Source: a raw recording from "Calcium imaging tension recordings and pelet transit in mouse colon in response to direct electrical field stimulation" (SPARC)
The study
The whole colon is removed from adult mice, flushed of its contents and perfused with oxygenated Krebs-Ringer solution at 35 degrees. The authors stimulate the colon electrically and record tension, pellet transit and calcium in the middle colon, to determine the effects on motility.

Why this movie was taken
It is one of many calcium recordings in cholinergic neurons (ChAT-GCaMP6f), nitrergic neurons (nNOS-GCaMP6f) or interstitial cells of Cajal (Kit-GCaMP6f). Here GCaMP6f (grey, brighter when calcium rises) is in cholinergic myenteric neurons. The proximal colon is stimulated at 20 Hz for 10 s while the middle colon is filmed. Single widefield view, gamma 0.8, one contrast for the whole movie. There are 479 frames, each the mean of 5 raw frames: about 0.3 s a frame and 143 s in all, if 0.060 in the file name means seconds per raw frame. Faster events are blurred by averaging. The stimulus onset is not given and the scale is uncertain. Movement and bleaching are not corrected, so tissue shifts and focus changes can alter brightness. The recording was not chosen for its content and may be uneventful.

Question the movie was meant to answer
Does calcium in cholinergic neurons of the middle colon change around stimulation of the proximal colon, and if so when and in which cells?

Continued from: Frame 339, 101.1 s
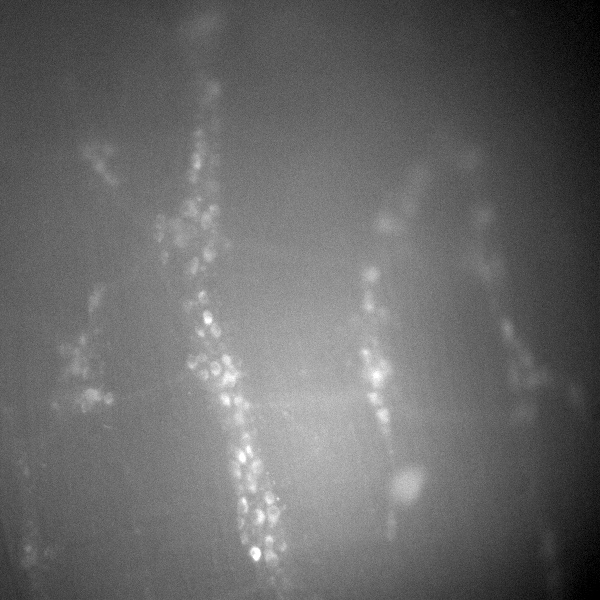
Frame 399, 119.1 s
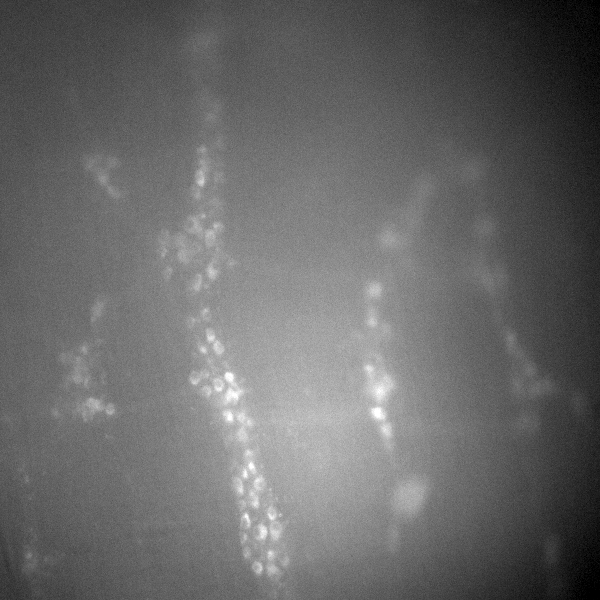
Cholinergic neurons stay in sparse firing, with no second network event more than 80 s after the first, but the same few cells in separate ganglia keep firing in step. Cells in the neighbouring ganglion and in the ganglia on both sides rise together again at 102.3 s. At 116.4 s four neurons flare in one 0.3 s step: two at opposite ends of the sharp ganglion, one in the ganglion on one side and one in the most distant ganglion on the other. Their immediate neighbours and the round body change little, so focus is an unlikely cause. These cells probably share a common input, or are linked by interneurons running along the colon.

Other pairings are looser. A soma at the edge of the sharp ganglion's bright group fires at 110 to 111.5 s and again from 117.6 s. A spot in the neighbouring ganglion also fires at both times, but it starts about 2 s earlier on the first occasion. No tract visibly brightens.

The wall rocks along the ganglia, with peaks at about 105 and 112.5 s and a larger push of about a cell's width from 116 s that is near its peak at 119.1 s. The sharp ganglion shortens by about 2% after the 112.5 s peak, so weak phasic circular contraction continues. The 116.4 s volley comes just as the largest push begins, but one coincidence does not show that it caused it.

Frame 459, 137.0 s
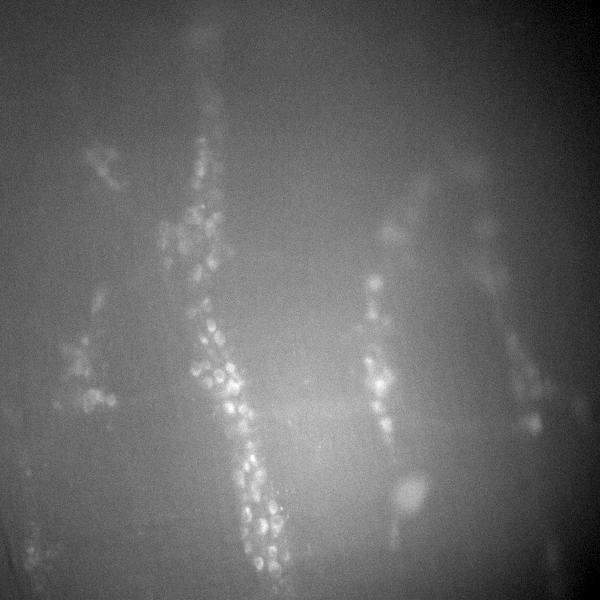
Cholinergic neurons continue the joint bursting for a moment and then return to sparse, unrelated flares, with no second network event about 100 s after the first. At 119.4 s, and again at 120.6 s, cells in the two ganglia flanking the pair in the middle brighten in the same 0.3 s step; the first time a soma near the sharp ganglion's end and the neighbouring ganglion's spot are bright with them. The soma at the edge of the bright group stays active until about 122.4 s, longer than that spot, so any shared input does not hold every cell active equally long.

The later flares look independent. A spot in the ganglion on the other side of the sharp one flares only at about 131.0 s, and one in the ganglion beyond the neighbouring one is bright at 137.0 s. Most rings stay steady and no tract clearly brightens.

The wall goes on rocking along the ganglia every 6.5 s or so, with peaks at about 119.5, 126 and 133 s and swings of up to a cell's width or more. The sharp ganglion's cells draw together by 1 to 2.5% about a second after each peak and spread again before the next. This repeated cycle fits weak phasic circular contraction and relaxation better than a single stretch. It carries on while few neurons fire, so it does not need cholinergic bursts in view.

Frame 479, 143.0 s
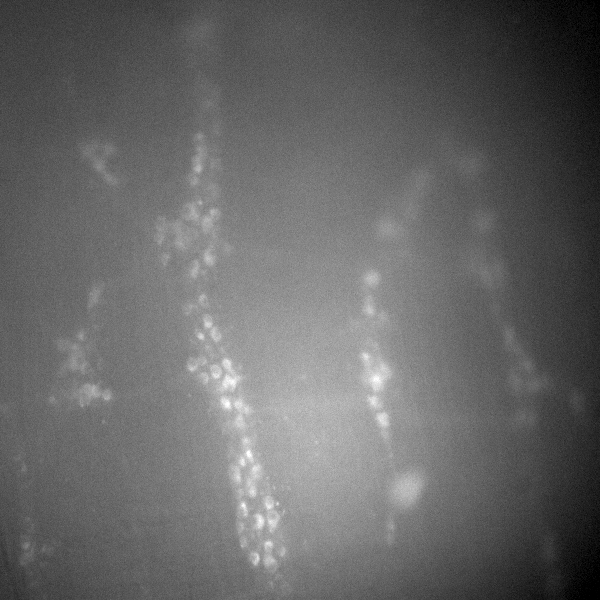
Cholinergic neurons end the recording in the same sparse firing, now with bursts of only a second or two. The spot in the ganglion beyond the neighbouring one, bright at 137.0 s, has dimmed by 137.9 s and is near baseline by 139.1 s. A cell in the neighbouring ganglion's main group then flares at 142.1 s, having been quiet at 140.9 s, and is already fading at 143.0 s. Another spot in the ganglion beyond brightens at the same moment, a further instance of cells in separate ganglia firing together. The sharp ganglion's rings stay steady and no tract brightens.

The wall makes one more swing along the ganglia, peaking at about 139.5 s, and the sharp ganglion shortens by about 2% as it returns, so weak phasic contraction is still going on.

Across the movie, only the event from 36.5 to about 49 s recruits many cholinergic neurons across ganglia. Its abrupt end in all tracts at once, and a matching onset in three other recordings made with the same protocol, make proximal stimulation much the likeliest cause, although the stimulus itself is not marked. The large wall movement and local shortening came only after this firing had stopped.

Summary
These cholinergic neurons form myenteric ganglia linked by fibre tracts, a network that relays activity along and around the colon and drives its muscle. Until about 36 s, single neurons fire in scattered bursts while the wall rocks gently every 6.5 s, probably by phasic contractions driven by interstitial cells of Cajal; the rocking pauses from 30 s. At 36.5 s calcium rises in all visible tracts and, within about a second, in many somata across several ganglia. Recruitment is selective and keeps changing: by 38.9 to 40.7 s some cells have dimmed while neighbours join. A brief revival at 47 to 48.8 s is followed at 49.1 s by a simultaneous drop in every tract, and most cells are near rest by 52.7 s.

The wall is pulled across the ganglia during the event, held there, and released from 50.9 s. It then moves quickly along them, some four cell widths by 57.7 s, and the sharp ganglion shortens by about 6% at 59 s and 5% at 65.5 s, probably local circular contraction. Rocking with 1 to 2% shortening then continues to the end. Neuronal firing is sparse again, but a few cells in separate ganglia repeatedly fire together.

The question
Yes, with the caveat that the stimulus is not marked. Calcium in cholinergic neurons of the middle colon clearly changes once as a network, from 36.5 s to about 49 s. Responders include a subset of somata in the sharp ganglion, the main cells of the neighbouring ganglion, cells in the flanking ganglia, and connecting tracts. Compare 35.9 s, 38.9 s and 52.7 s; 36.5 to 37.4 s shows the onset and 48.8 to 49.1 s the end. Three other recordings made with the same protocol begin their response within about 1.5 s of the same moment and their largest movement soon after 50 s, so a chance spontaneous motor complex is unlikely. In related work, proximal stimulation likewise excites some cholinergic neurons within a second and is often followed by contraction just after it stops [PMC11937701]. The response lasts about 12.5 s on this clock; it would match 10 s if raw frames were nearer 0.05 s apart, which would shorten all times given here. Blurred ganglia mix cells, saturation hides peaks, and ChAT alone cannot separate motor neurons, interneurons and sensory neurons.

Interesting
1. After the event, cells in separate ganglia fire within the same 0.3 s step, notably at 67.0, 100.5 and 116.4 s. From 68 s on, such coincidences are about twice as frequent as chance; before 35 s they are not, though that period is short. They may share an input from long interneurons. I am confident of the coincidences, less of any link to stimulation. Test with longer baselines and by blocking nicotinic transmission with hexamethonium.

2. Firing turns over within seconds, with adjacent cells changing in opposite directions. Functional classes may fire in sequence, or some may adapt. I am confident of the turnover, not its cause. Test by repeating the stimulus and identifying cells afterwards by immunostaining.

3. The large contraction starts about 6 s after the evoked firing ends, when the neurons in view are near rest, and pulses at the 6.5 s interval of the earlier rocking. It could be rebound after inhibition, or excitation arriving from elsewhere. The delay is clear; the cause is not. Test with time-stamped stimuli, simultaneous tension recording and wide-field motion tracking, with and without nitric oxide synthase inhibition.

